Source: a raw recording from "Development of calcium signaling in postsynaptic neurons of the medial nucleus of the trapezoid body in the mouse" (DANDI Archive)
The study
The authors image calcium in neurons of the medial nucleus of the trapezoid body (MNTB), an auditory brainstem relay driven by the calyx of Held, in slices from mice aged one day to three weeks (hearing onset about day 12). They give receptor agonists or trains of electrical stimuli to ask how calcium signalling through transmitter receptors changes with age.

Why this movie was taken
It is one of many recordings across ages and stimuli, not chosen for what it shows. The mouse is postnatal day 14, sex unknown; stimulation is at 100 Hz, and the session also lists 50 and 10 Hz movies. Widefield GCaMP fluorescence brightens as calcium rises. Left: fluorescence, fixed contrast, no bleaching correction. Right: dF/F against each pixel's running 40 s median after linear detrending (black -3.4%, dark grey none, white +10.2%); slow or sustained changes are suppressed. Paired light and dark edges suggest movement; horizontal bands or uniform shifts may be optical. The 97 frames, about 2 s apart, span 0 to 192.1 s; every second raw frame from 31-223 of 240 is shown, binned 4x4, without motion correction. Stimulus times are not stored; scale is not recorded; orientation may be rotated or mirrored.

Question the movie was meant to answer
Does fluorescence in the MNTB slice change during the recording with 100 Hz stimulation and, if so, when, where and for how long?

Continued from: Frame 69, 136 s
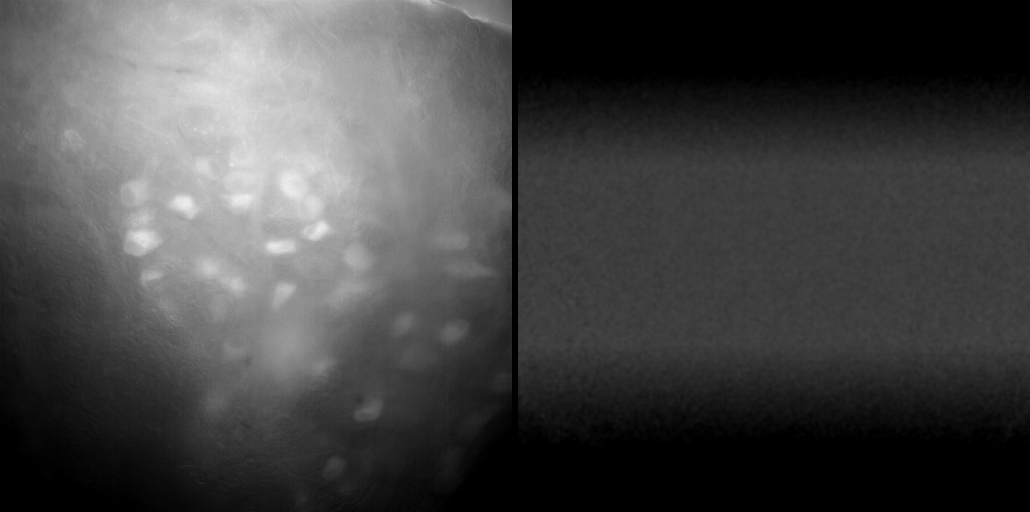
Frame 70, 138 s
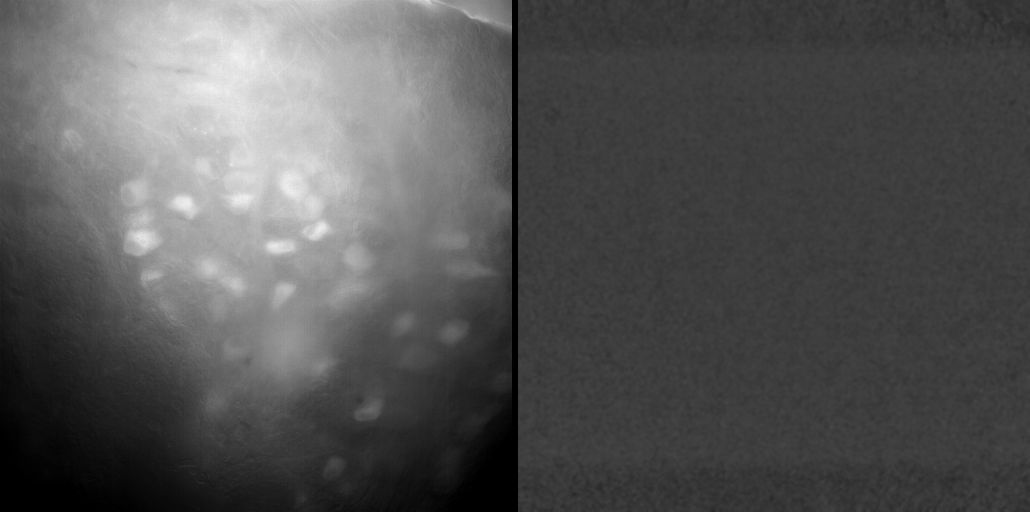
The MNTB neurons remain at rest, and those hidden by the darkening at 136 s show no calcium response now that it has lifted. The isolated cell and most of the outer neurons on the dim side match their surroundings. The earlier episode there took several seconds to fade, so a similar rise at 136 s should have left a cell-shaped remnant. This largely removes the concern I raised about a hidden response, although a very brief or weak one could still have been missed.

The recovery itself is not calcium re-entering cells: somata, neuropil and background all return together within 2 s, without overshoot or differences between neurons. That strengthens the illumination or exposure reading, and the faint dark margins that remain are probably the same effect, much weaker. Nothing suggests a second train response, but a small, lasting calcium change could still be absorbed by the running median.

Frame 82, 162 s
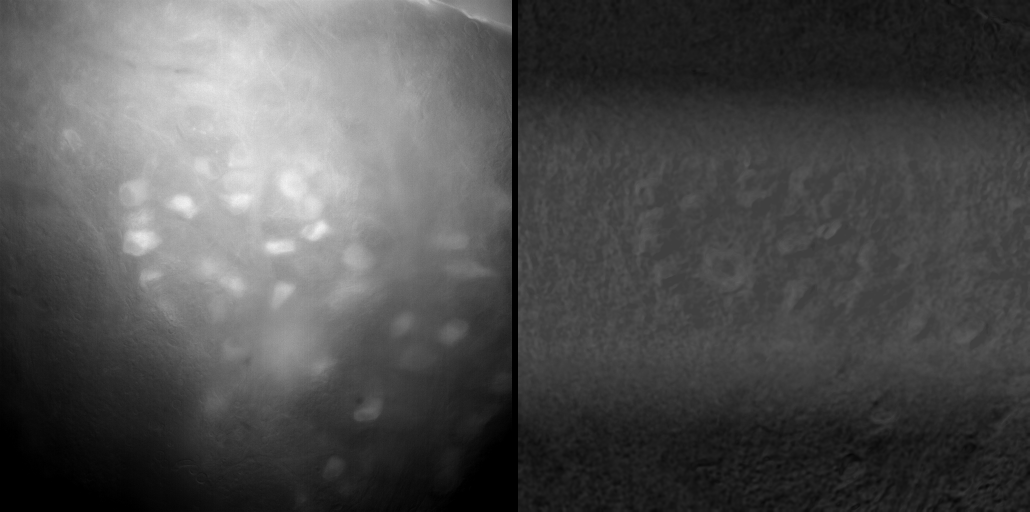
One neuron low in the cluster begins to lose its GCaMP signal, while the others show no clear second calcium transient. The excess brightness of its hazy soma over the tissue around it is nearly steady up to 152 s, starts to fall at about 154 s and is down by roughly a quarter at 162 s. The pale halo around this soma at 162 s is not new light: relative to tissue farther out, the ring dims as well, as expected if less of the soma's blurred glow reaches it, and the running median makes its earlier level look bright. Loss of indicator, falling calcium or a local focus change could start such a decline.

The slice also moves again. Paired edges appear on somata across the cluster and dim side at 146 s, strengthen by 150 s, change direction at 154 s and are nearly gone at 158 s, as neurons carried sideways and back would show. At 162 s many cluster neurons gain pale rims while the tissue of the whole central band brightens by about 1%, so a further small shift with an optical change is likely. The band pattern ignores cell outlines. A real second response should persist and fill the somata.

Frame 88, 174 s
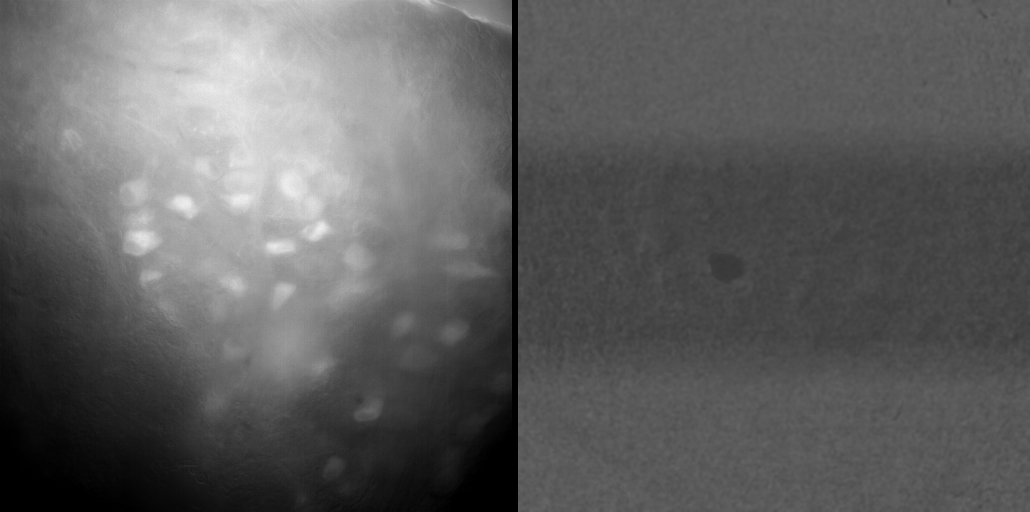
The neuron low in the cluster is losing its GCaMP signal steadily, while the others show no shared calcium transient. Its hazy soma keeps about three quarters of its excess brightness at 162 s, half at about 168 s and a quarter at 174 s, when it is barely distinguishable beside its brighter neighbour. The sharp, soma-sized patch seen in dF/F at 164-172 s marks this decline but not its depth: a soma that dims in every frame equals its own running median, while tissue around it sits slightly above.

Membrane damage could let GCaMP leak out over such a time, and calcium falling from a high resting level would also dim the soma. The tissue around the cell dims rather than brightens, so no leaked indicator is seen, although it could be too dilute. Because the neighbour stays bright, general bleaching, illumination or whole-slice defocus do not explain the loss; a change in this one cell's depth still might.

No other soma fills with signal, so no second train response is supported. The bands at 174 s again look optical.

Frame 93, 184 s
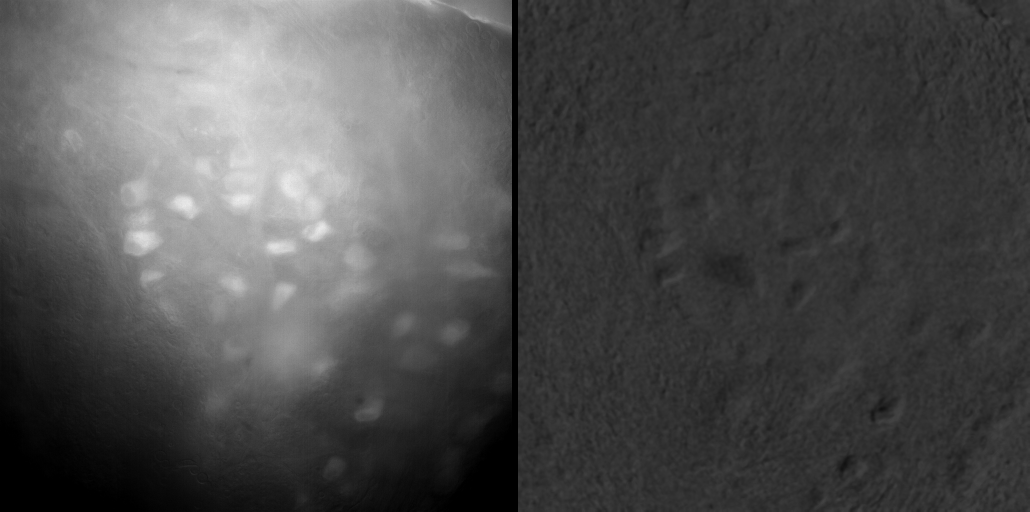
The neuron low in the cluster shows no recovery of its GCaMP signal and goes on dimming: the soma's excess over the surrounding tissue falls from about a quarter of its earlier level at 174 s to only a few percent at 184 s. Its dark patch loses its sharp cell outline between 176 and 180 s, but this does not mean calcium is returning. By 184 s a softer dark area extends slightly beyond the former soma, as expected when the blurred glow the cell cast on its surroundings disappears with it. If the membrane was damaged, the indicator has left without a visible cloud. Continued dimming for another reason or a local focus change could look similar, and rupture remains unproven.

The other neurons show no shared calcium rise. From 180 s, cluster somata and outer cells on the dim side gain paired edges with the same polarity, strengthening to 184 s while the background ripples, so the whole slice is probably shifting again. The 178 s brightening spares the cluster and vanishes within 2 s, so it is again probably optical, and no second train response is supported.

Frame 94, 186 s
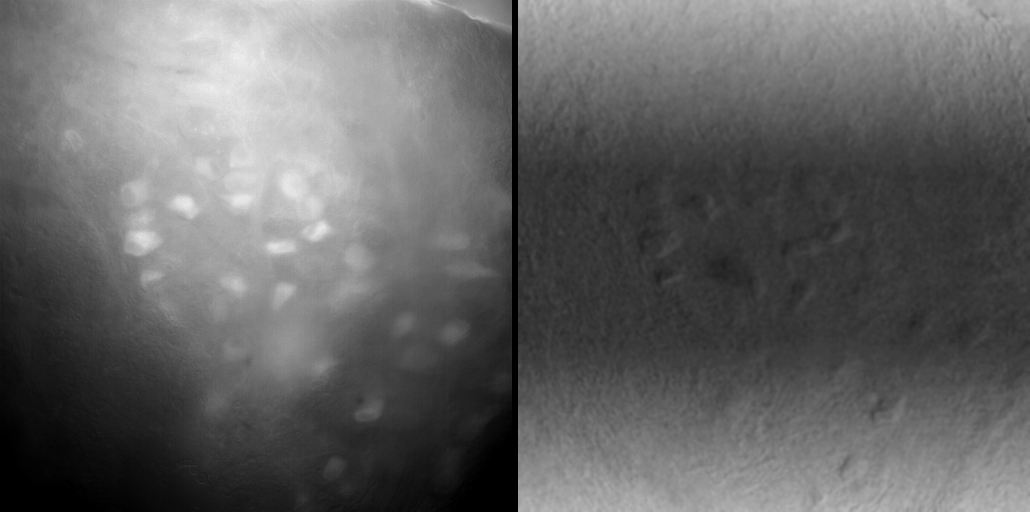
The MNTB neurons show no calcium response in this step, and the large brightening at 186 s is very unlikely to be synaptic activity. It fills both outer zones across the full width within 2 s, continues past the slice border and includes somata, neuropil and empty background alike, while sparing the main cluster, where a calyceal train should act most strongly. Its layout matches the 30 s event, so uneven illumination or exposure again fits best. The outermost dim-side neurons, which took part in the 94-108 s episode, lie within it but keep only their paired edges and do not rise as whole somata above their surroundings. A small response there could still be masked.

The cluster somata keep the same edge polarity, so the slice probably remains displaced. The neuron that lost its signal has not recovered: a soft dark patch persists at its site, still compatible with leaked GCaMP, though rupture remains unproven.

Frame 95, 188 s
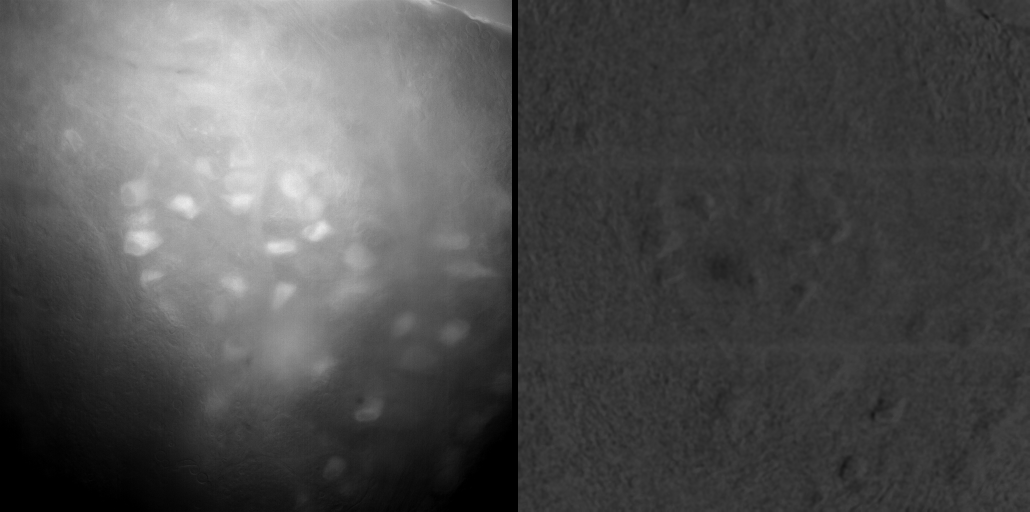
The MNTB neurons remain without a detectable calcium response, including the dim-side cells that could have been masked at 186 s. With the broad brightening gone, two of these outer somata show a dark edge on one flank, with a fainter pale edge opposite on the clearer one, and neither is raised across its whole body. Their earlier episode took several seconds to fade, so a similar response at 186 s should have left a cell-shaped remnant; only a weaker or briefer one could have been missed. Cluster somata keep faint edges of the same polarity, so the slice probably remains slightly displaced.

The soft dark patch persists at the site of the neuron that lost its signal, and no soma has reappeared there. Its survival through both the brightening and its reversal shows that it is a local change, separate from the illumination. Dispersing GCaMP after membrane rupture still fits, but slow dimming or local defocus does too.

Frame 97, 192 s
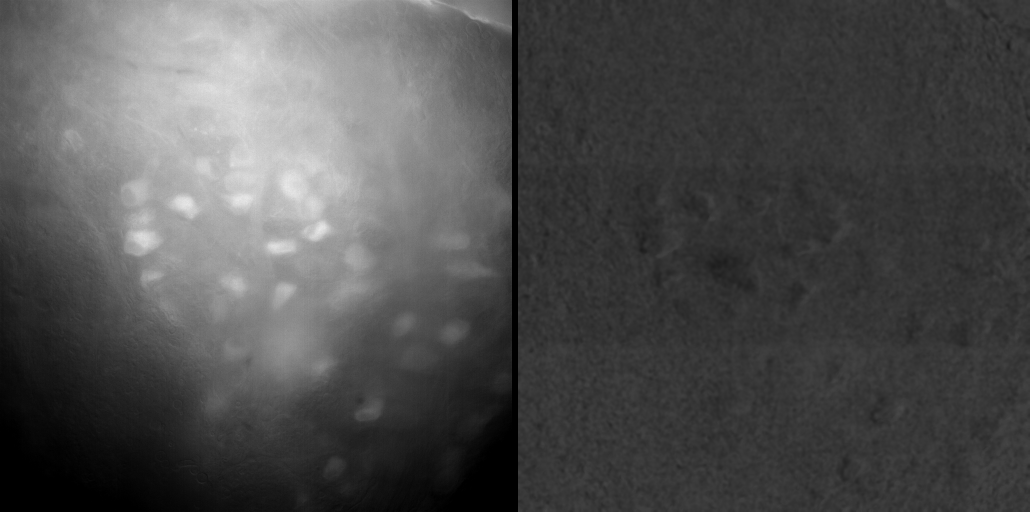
The MNTB neurons end the recording without a second detectable calcium response. Cluster somata keep narrow dark edges on one flank and pale edges on the other through 192 s, while the edges on the dim-side cells weaken. The tissue therefore probably remains slightly displaced, perhaps unevenly, and no soma fills with signal.

The neuron that lost its GCaMP signal does not reappear; from 188 s its site is no brighter than the tissue around it, so the loss is essentially complete about 35 s after it began. The core of its dark patch softens while the dark area stretches toward the brighter neighbouring soma. The neighbour's own dark motion edge probably merges with the patch, and the neighbour keeps its brightness, so a second cell is not failing.

Over the whole recording, the episode at about 92-108 s remains the only candidate for a 100 Hz response. It peaks at 96 s, is strongest in somata and haze on the dim side and reaches the nearer half of the cluster. Its graded decay fits calcium clearance, and other recordings of this dataset brighten at the same time, which makes stimulation the likely trigger. Concurrent movement and the missing stimulus time leave synaptic origin unproven. Most cluster neurons show no convincing response of their own, although small or sustained changes could be missed.

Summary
MNTB principal neurons are usually driven by a single calyx of Held. Its glutamate opens AMPA and NMDA receptors, depolarisation opens voltage-gated calcium channels, and pumps, exchangers and buffers then restore low calcium. In this P14 slice, the neurons show no shared calcium transient from 0 to about 90 s. The elongated soma gains about 2% over its surroundings between 14 and 26 s and keeps it, which may be focus or lasting calcium; the cluster's paired edges (about 40-70 s) follow tissue movement. Broad brightening begins at 92 s. At 94 s an isolated cell and several neurons and hazy neuropil on the dimmer side rise, and the signal peaks at 96 s, at about 7-10% on the dim side and 4-6% in the nearer half of the cluster. The haze is almost gone by 106 s and most somata by about 108-110 s, which fits calcium entry followed by clearance, although the slice was also moving. No second episode follows. From about 154 s, one neuron low in the cluster steadily loses its fluorescence, reaching half at about 168 s and background by 188 s. Broad bands, including those at 30, 136 and 186 s, ignore cell outlines and are probably optical.

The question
Yes: fluorescence changes once in a way that fits a response, from 92-94 s, peaking at 96 s and fading to about 106-110 s, mainly in outer somata and haze on the dimmer side, with haze reaching the nearer half of the cluster. Stimulation is the likely trigger, because recordings from this and other mice, at other ages and frequencies, also begin to brighten at about 92 s. Synaptic origin is not proven: stimulus times are missing, slices also move then, and about 2% of the brightening is uniform across distant tissue and probably optical. Most cluster neurons rise no more than their surroundings. Two-second sampling could miss brief transients, and the running median could hide sustained ones, so absence of a detected cluster response is not proof of no response.

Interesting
One cluster neuron fades to background over about 35 s while its neighbour stays bright. The halo and sharp dark patch in dF/F come from the running median during a steady decline, and no cloud of leaked GCaMP is seen. Membrane damage with dilute leakage is plausible (low to moderate confidence); a local focus change or calcium falling from a high resting level could look similar. Adding propidium iodide and taking z-stacks before and after would separate these.

The candidate response favours outer, dimmer cells over the bright cluster. The stimulated axons may reach only some neurons, or high resting GCaMP fluorescence may mask small rises in the others (low confidence). Moving the electrode, blocking glutamate receptors, and comparing patch-recorded bright and dim cells with calibrated calcium would test this.

The isolated cell brightens for one frame at 94 s and has largely faded by 96 s, when displacement is greatest, whereas the haze takes several seconds and some somata longer. Cells may differ in calcium load or clearance, and thin processes may clear faster than cell bodies, although out-of-focus cells or movement could mimic this (low confidence). Faster two-photon imaging of time-locked trains, with motion correction and soma-targeted versus cytosolic GCaMP, would show whether the differences are real.

